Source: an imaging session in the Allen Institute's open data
# A motor cortex neuron that mastered its task by returning to normal

On its first day with a brain–computer interface, a mouse had to earn water by activating one neuron in its motor cortex. It succeeded on 4 of the first 10 trials and on 73 of the next 78. The neuron's activity rose more than sixfold, the largest gain among 437 cells. This looks like a brain finding the one cell that matters and turning it up.

The minutes before the task tell a different story. The neuron was already about as active while the mouse sat with nothing to do. It fell nearly silent when the task began, and then took three and a half minutes to come back. Most of its apparent gain was a recovery from that silence. Around this cell, the circuit held a second surprise: two small, scattered groups of neurons that switched on for about a hundred seconds, vanished, and returned minutes later.

## The circuit and the task

Layer 2/3 of motor cortex is a network of interconnected excitatory neurons, held in check by local inhibitory cells. It combines sensory and thalamic input and drives the deeper layers that send commands to the brainstem and spinal cord. In natural movement, nobody knows exactly which of its cells produce the outcome. An interface removes that doubt, because the experimenter picks one "conditioned neuron" and makes reward depend on it alone.

Other work with this task found that mice improve within minutes. The conditioned neuron's activity roughly doubles from the start of a session while most neighbours change little, and local connections change too (Daie and colleagues, 2026, bioRxiv preprint).

Here the animal was a head-fixed, 14-week-old female whose excitatory neurons carried the calcium indicator GCaMP6s. The 437 cells lay 150 micrometres deep in a patch of primary motor cortex about 0.8 millimetres wide. Activity is given as ΔF/F, the rise in a cell's fluorescence relative to its baseline brightness, which is a slow and indirect measure of firing.

Each trial began with a water spout withdrawing and a tone sounding. Whenever the conditioned neuron exceeded a threshold, the spout stepped closer, about a tenth of a second later. If it arrived within ten seconds, a lick released water. After two seconds for drinking, the next trial waited until the neuron had been quiet for half a second. The task ran for 88 trials in 15 minutes, with about three minutes of rest on either side. It was made harder around trials 25 and 46, so that full spout speed finally required 2.8 times as much activity above threshold.

The first rest followed 19 minutes of stimulating cells with light to map their connections. The conditioned neuron was picked about a minute into that rest, and its threshold was set near its median resting brightness. All the measurements below come from this one session.

## The conditioned neuron fell quiet, then recovered its resting activity

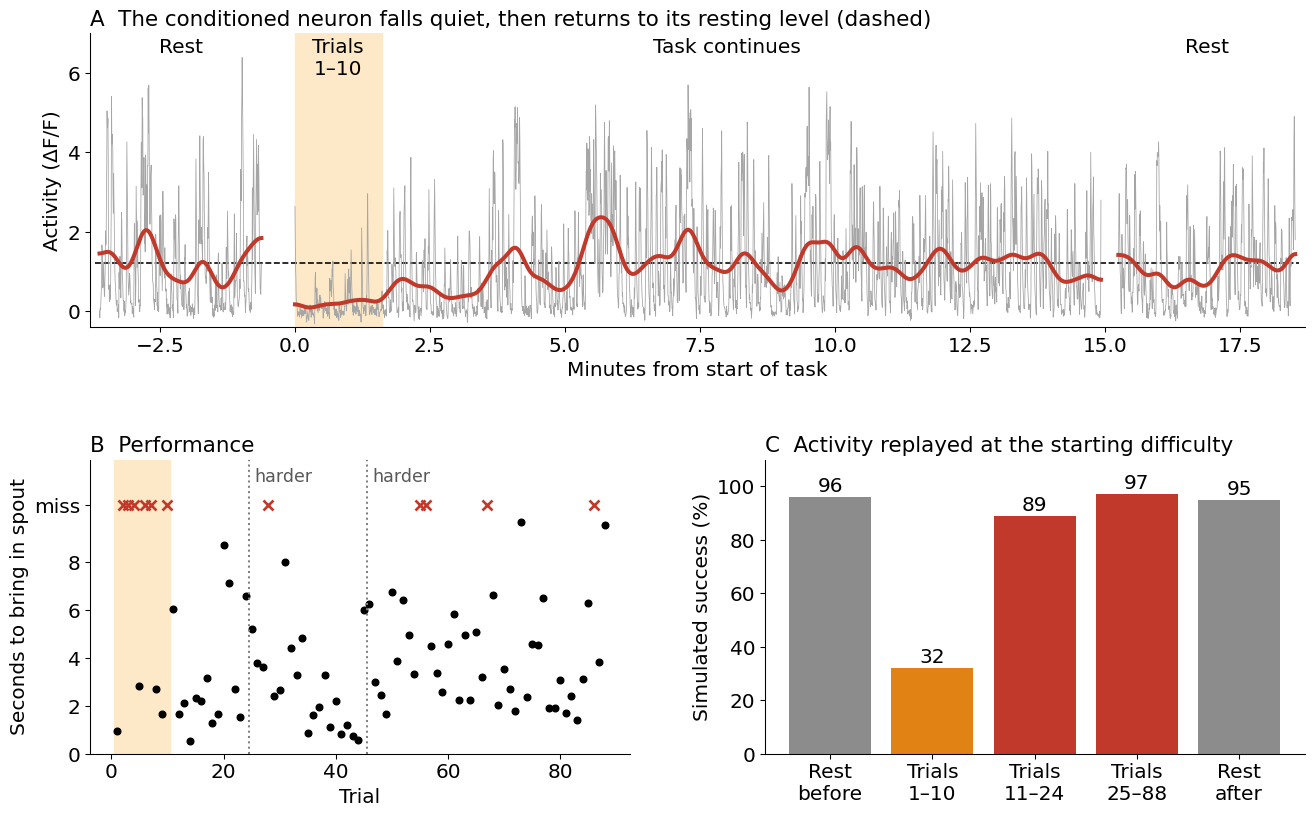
At rest the conditioned neuron was the 14th most active cell in the field. It produced about 16 large calcium bursts a minute and averaged 1.23 ΔF/F. Over the first ten trials, which took 97 seconds, it produced about four bursts a minute and averaged 0.19, a fall of 84%. It climbed to 0.53 in trials 11 to 24 and to 1.25 from trial 25 onward. During the rest after the task it averaged 1.06. Picking a lively cell flatters the first rest, which averaged 1.04 once the choice was made, but the late task's excess over these lower values was within the cell's own variability.

The early silence lay far outside the cell's ordinary fluctuations. Its quietest 97 seconds in either rest period still averaged 0.76. Nor had it slipped out of focus: its baseline brightness changed by less than a tenth, and the glow of the surrounding tissue held steady.

Resting activity alone would have been enough to do the task, largely because the threshold was set from it. A simple model of the spout, which reproduces the outcome of 85 of the 88 real trials, can be driven by any stretch of the neuron's activity. At the starting difficulty, activity from before the task succeeds on 96% of simulated trials. Activity from the first ten trials succeeds on 32%, and activity from the late task on 97%. Even at the hardest setting, the untrained resting neuron scores 86% with a median time of 3.6 seconds. The practised mouse scored 91% at that setting, with a median of 3.8 seconds.

A plausible cause of the silence is a change in the animal's state. Tones, a moving spout and a free drop of water all arrived at once, and a naive mouse may have tensed or become highly alert. Other work shows that going from quiet wakefulness to movement suppresses some motor cortex neurons and excites others, at least in the deep layers (Schiemann and colleagues, 2015, Cell Reports). That this neuron recovered because the mouse settled down is a guess. Reward could equally have taught the mouse to return to the state in which the cell fires.

## Few other cells dipped and recovered so strongly

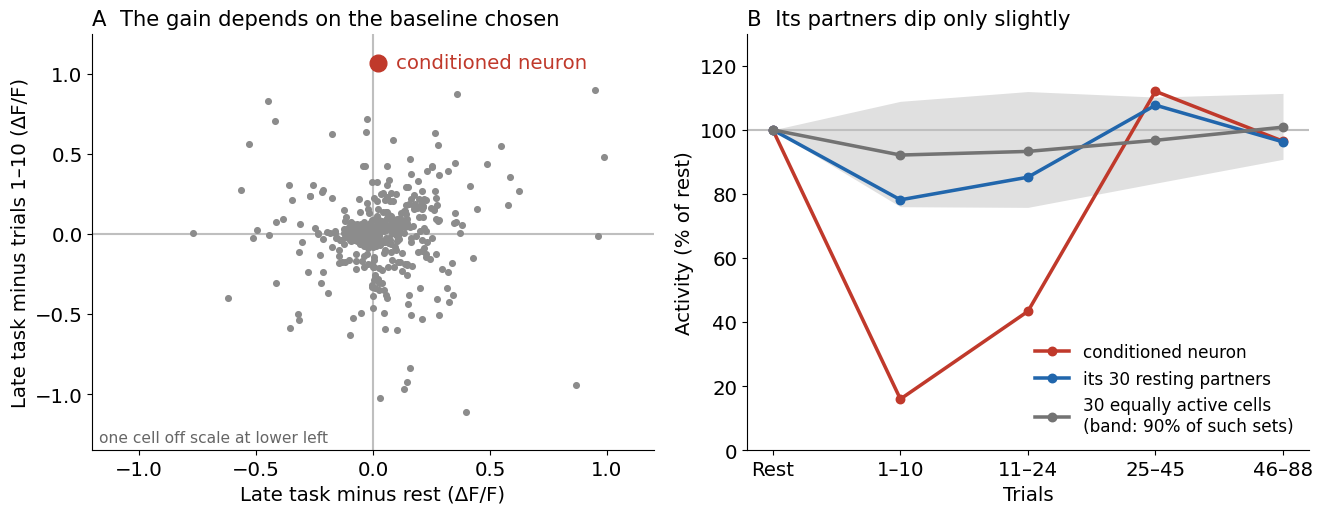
Measured from the first ten trials, the conditioned neuron's gain ranked first of 437. Measured from the first rest, it ranked 218th, in the very middle of the population. The same cell is either exceptional or ordinary, depending on where the comparison starts.

The circuit as a whole did not go quiet. The other cells averaged 0.35 ΔF/F at rest, 0.38 in the first ten trials and 0.39 late in the task. Instead, the start of the task redistributed activity, somewhat more than usual. Forty-three cells lost more than half of their activity and 61 more than doubled it. Equivalent comparisons later in the session gave 17 to 39 such losers and 17 to 36 such gainers. The conditioned neuron's fall was the fourth largest.

Little of its fate was shared. The 30 cells that had fluctuated most closely with it at rest dipped to 78% of their resting activity and then recovered fully. But other sets of 30 equally active cells dipped to 92% on average, and about one set in twelve fell as far as these partners. Being a neighbour conferred nothing. The 12 cells within 50 micrometres gained no activity on average, and gain was unrelated to distance across the field.

The partners at most hint at a common input that weakened when the task began. Judged from the other cells' activity, admittedly a loose guide, the neuron should have averaged 1.14 in the early trials, six times its actual level. It may depend unusually heavily on one input, or sit close to firing threshold so that a small loss of drive has a large effect. Its first-place rebound also leaves room for reinforcement aimed at this particular cell, especially as full recovery coincided with the first increase in difficulty.

## The neuron showed little sign of timing its bursts to the tone

The best evidence for real control comes from trials 11 to 24. The mouse succeeded on all 14 while the neuron was at less than half its resting activity. The cell rose from 0.40 in the second before the tone to 1.19 between one and two seconds after it. The evidence is weak, though. These tones nearly all came four to five seconds after a reward and followed an enforced quiet spell, so the cell may simply have been resuming after a pause. Randomly shifted trial times did as well about one time in eleven.

From trial 25 onward, even this timing was gone. The neuron averaged 1.28 before the tone and 1.10 after it, and trials begun at random moments would have finished about as quickly as the real ones. The burst just before reward grew by about a third, from 1.59 to 2.15. The large change came three to four seconds after reward, when firing could earn nothing. Activity there rose from 0.14 to 1.36.

This was costly, because the next trial could not start until the cell fell quiet. None of the first 18 rewards was followed by a hold-up of more than three seconds. Fourteen of the later ones were, and the longest lasted almost 19 seconds. With these delays and the harder settings, income fell from 7.4 rewards a minute in trials 11 to 24 to 5.2 afterwards. The simplest reading is that the cell had regained a continuous background drive, which the mouse had not learned to switch off.

## Drinking divides the circuit, and the conditioned neuron is on the quiet side

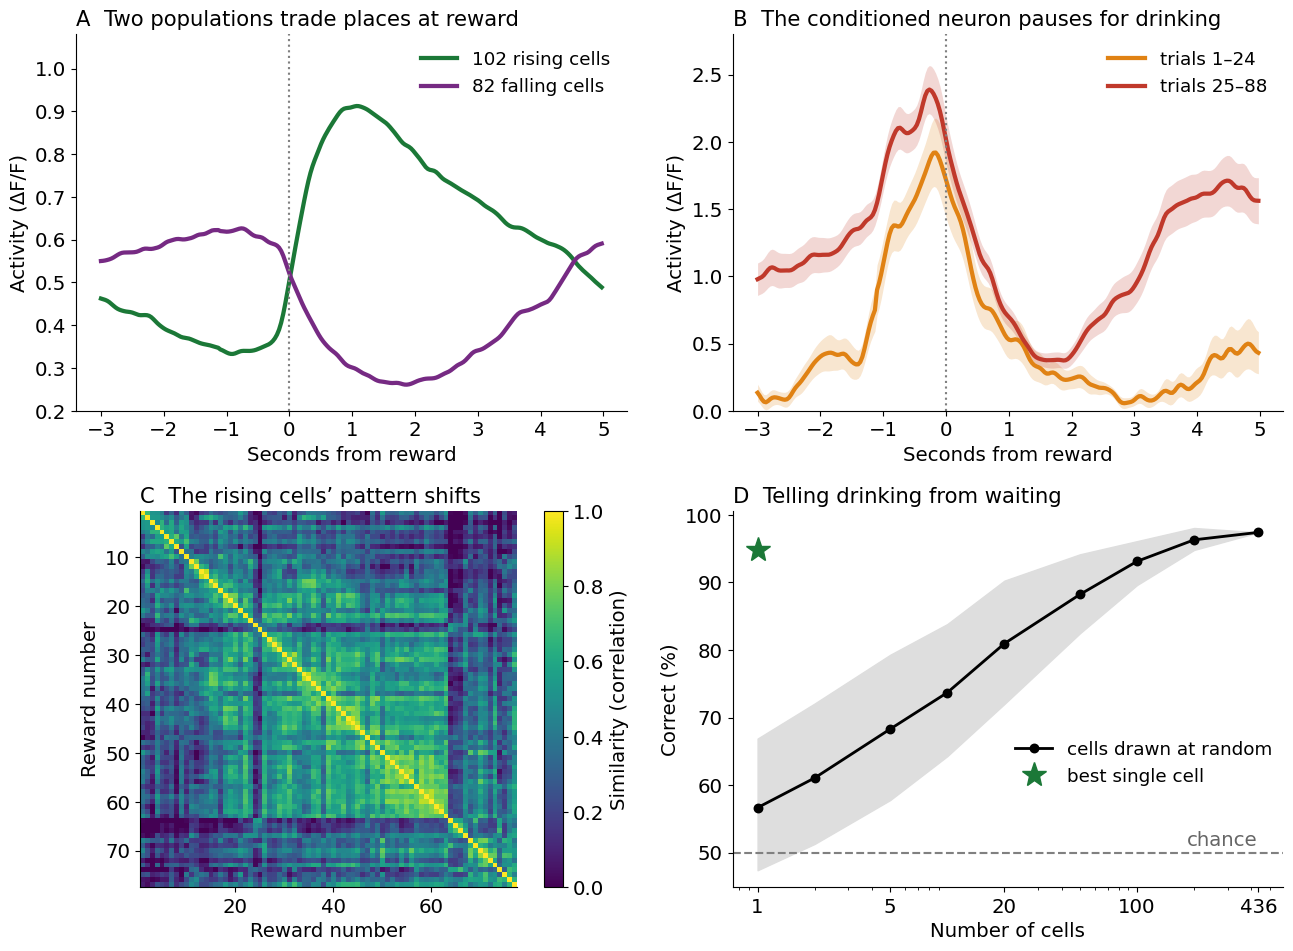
The arrival of the spout and the drinking that followed split the population (panel A). Activity rose in 102 cells (23%) and fell in 82 (19%), where chance would give about two of each. The rising cells began to climb as the mouse made the lick that released the water. They reached half their peak a median of 0.4 seconds after reward, and peaked at 1.1 seconds. Only ten were halfway up before the water came. This population probably takes part in licking or senses it, since it also responded to short, unrewarded bouts of licking, about a third as strongly.

The two populations took turns across the trial. Of the 51 cells excited when the spout withdrew and the tone sounded, 34 fell during drinking and only one rose. Each lick jolts the brain slightly, but discounting image movement leaves 78 rising and 47 falling cells. With no correction for background glow, 100 of the rising cells and 42 of the falling cells keep their classification. The split is therefore real, but the count of falling cells is uncertain.

The conditioned neuron also fell quiet during drinking (panel B). Any burst must end, but bursts that earned water were followed by an unusually deep pause. Two seconds after such a peak the cell stood at about 0.4, compared with 1.33 after peaks of similar size at rest. Its activity also dropped at the start of unrewarded licking. Local inhibitory neurons recruited by the rising population could produce this pause, although they were not visible in this mouse.

Drinking bouts shortened from a median of 3.2 seconds in the first quarter of rewards to 1.5 seconds in the last, which may help explain why the cell resumed firing sooner. Drinking cannot account for the initial silence. The neuron stayed quiet through the early failed trials, when no water came, although licks that missed the distant spout would have gone unrecorded.

## The drinking pattern shifts within minutes but stays easy to read

Cells kept the direction of their response much better than its strength. Of 45 cells clearly excited during the first quarter of rewards, only one was clearly suppressed in the last quarter. Yet only 15 were still clearly excited, where trial-to-trial noise alone would leave about 30, and 32 others had joined them. Across the population, responses in the first and last quarters correlated at 0.53, compared with 0.85 for equally large sets of rewards interleaved in time.

Single rewards show how quickly the emphasis moved (panel C). The pattern of activity among the rising cells correlated at 0.64 for rewards less than 20 seconds apart. This fell to 0.47 at one to two minutes and to 0.32 beyond four minutes, so part of the pattern endured. The decline was nearly identical between rewards with matching numbers of licks. Some of the change came in jumps, the sharpest at the 64th reward.

The message survived this turnover (panel D). On trials not used to build the readout, five randomly chosen cells distinguished drinking from waiting 68% of the time, against 50% by chance. Twenty cells reached 81%, fifty reached 88%, and a hundred reached 93%. A population readout fixed on the first quarter of trials was still 74% to 92% correct in the last, depending on how it weighted the cells. A few cells were remarkably dependable. The best single cell scored 95%, and one neuron increased its activity at 76 of the 77 rewards.

The circuit thus seems to hold a small reliable core within a larger, shifting membership. The shifts need not reflect changing synapses. In visual cortex, changes in behavioural state account for part of such drift (Sadeh and Clopath, 2022, eLife), and this mouse was presumably becoming less thirsty. A slight change of focus may also contribute, since cells whose baseline dimmed more tended to lose more of their response (rank correlation 0.40).

## Two scattered groups switch on for about a hundred seconds at a time

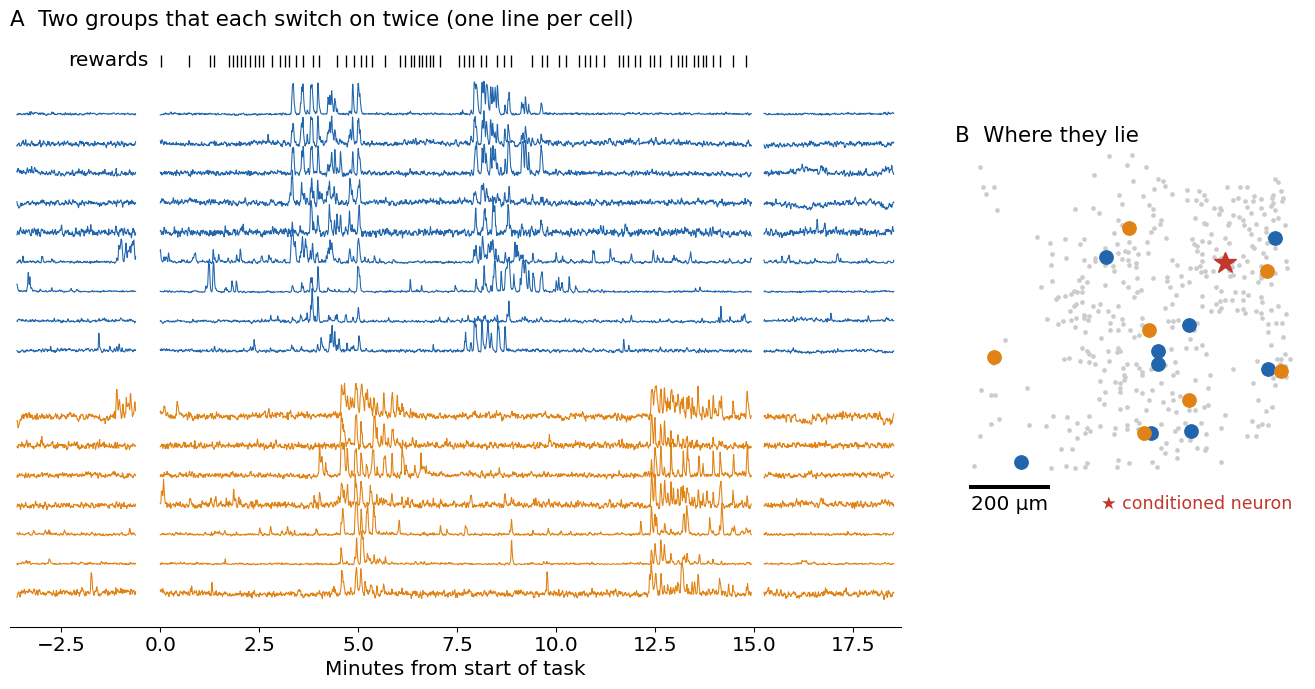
The most unusual cells were largely quiet for most of the recording. A group of nine (blue) came on abruptly 3.3 minutes into the task and burst together for 104 seconds. It then fell quiet for almost three minutes and returned for another 104 seconds. Its activity during these episodes was about four times its level at other times. A separate group of seven (orange) came on at 4.6 minutes for 94 seconds. Apart from one brief flicker, it stayed away for six minutes. It returned just as the drinking pattern made its sharpest jump, and stayed for the last two and a half minutes of the task.

The same cells came back each time. Of the ten cells most selective for a group's first episode, six for the blue group and seven for the orange were among the twenty most selective for its second. None of a thousand shuffles of cell identity matched this recurrence, even when free to choose the most favourable periods.

Members were no closer together than other cells, typically lying 330 to 390 micrometres apart. Even so, their activity correlated at about 0.4, while the typical pair in the field correlated at almost zero. The most tightly coupled of all 95,266 pairs, with a correlation of 0.80, belonged to the blue group and lay nearly 600 micrometres apart. The groups did not follow image movement, and the tissue around them did not brighten during their episodes.

Within an episode, the trial loosely organised the bursts. The orange group fired mainly during drinking. The blue group fired after trial onset in its first episode, and during drinking as well in its second. Neither tracked the conditioned neuron. Something slow seems to have decided whether a group was available, while faster events decided when it fired.

One guess is posture. Motor cortex neurons in rats encode the position of the trunk and head (Mimica and colleagues, 2023, Nature Communications). A mouse that moved a paw or shifted its weight, and held that position for a minute or two, could bring one set of cells within reach of threshold. Both blue episodes began within a minute of an increase in difficulty, which might have prompted such a shift. Another possibility is that the members excite one another and share a slowly fading rise in excitability. Without a measure of body movement, these explanations cannot be separated.

## What this session suggests

In this mouse, which layer 2/3 cells were active depended on conditions that changed over minutes. The start of the task silenced some cells and recruited others. Part of the drinking response moved from cell to cell, and whole groups came and went. The conditioned neuron's rise took place among these shifts and was of the same timescale.

One first session cannot show that reward played no part, and it does not contradict the connection changes reported across many animals. It does show that a steep learning curve, together with the largest gain of any cell in the field, can occur without the conditioned neuron settling clearly above its resting activity. With a threshold set from that activity, what this cortex needed on its first day was a pattern of firing it already had.

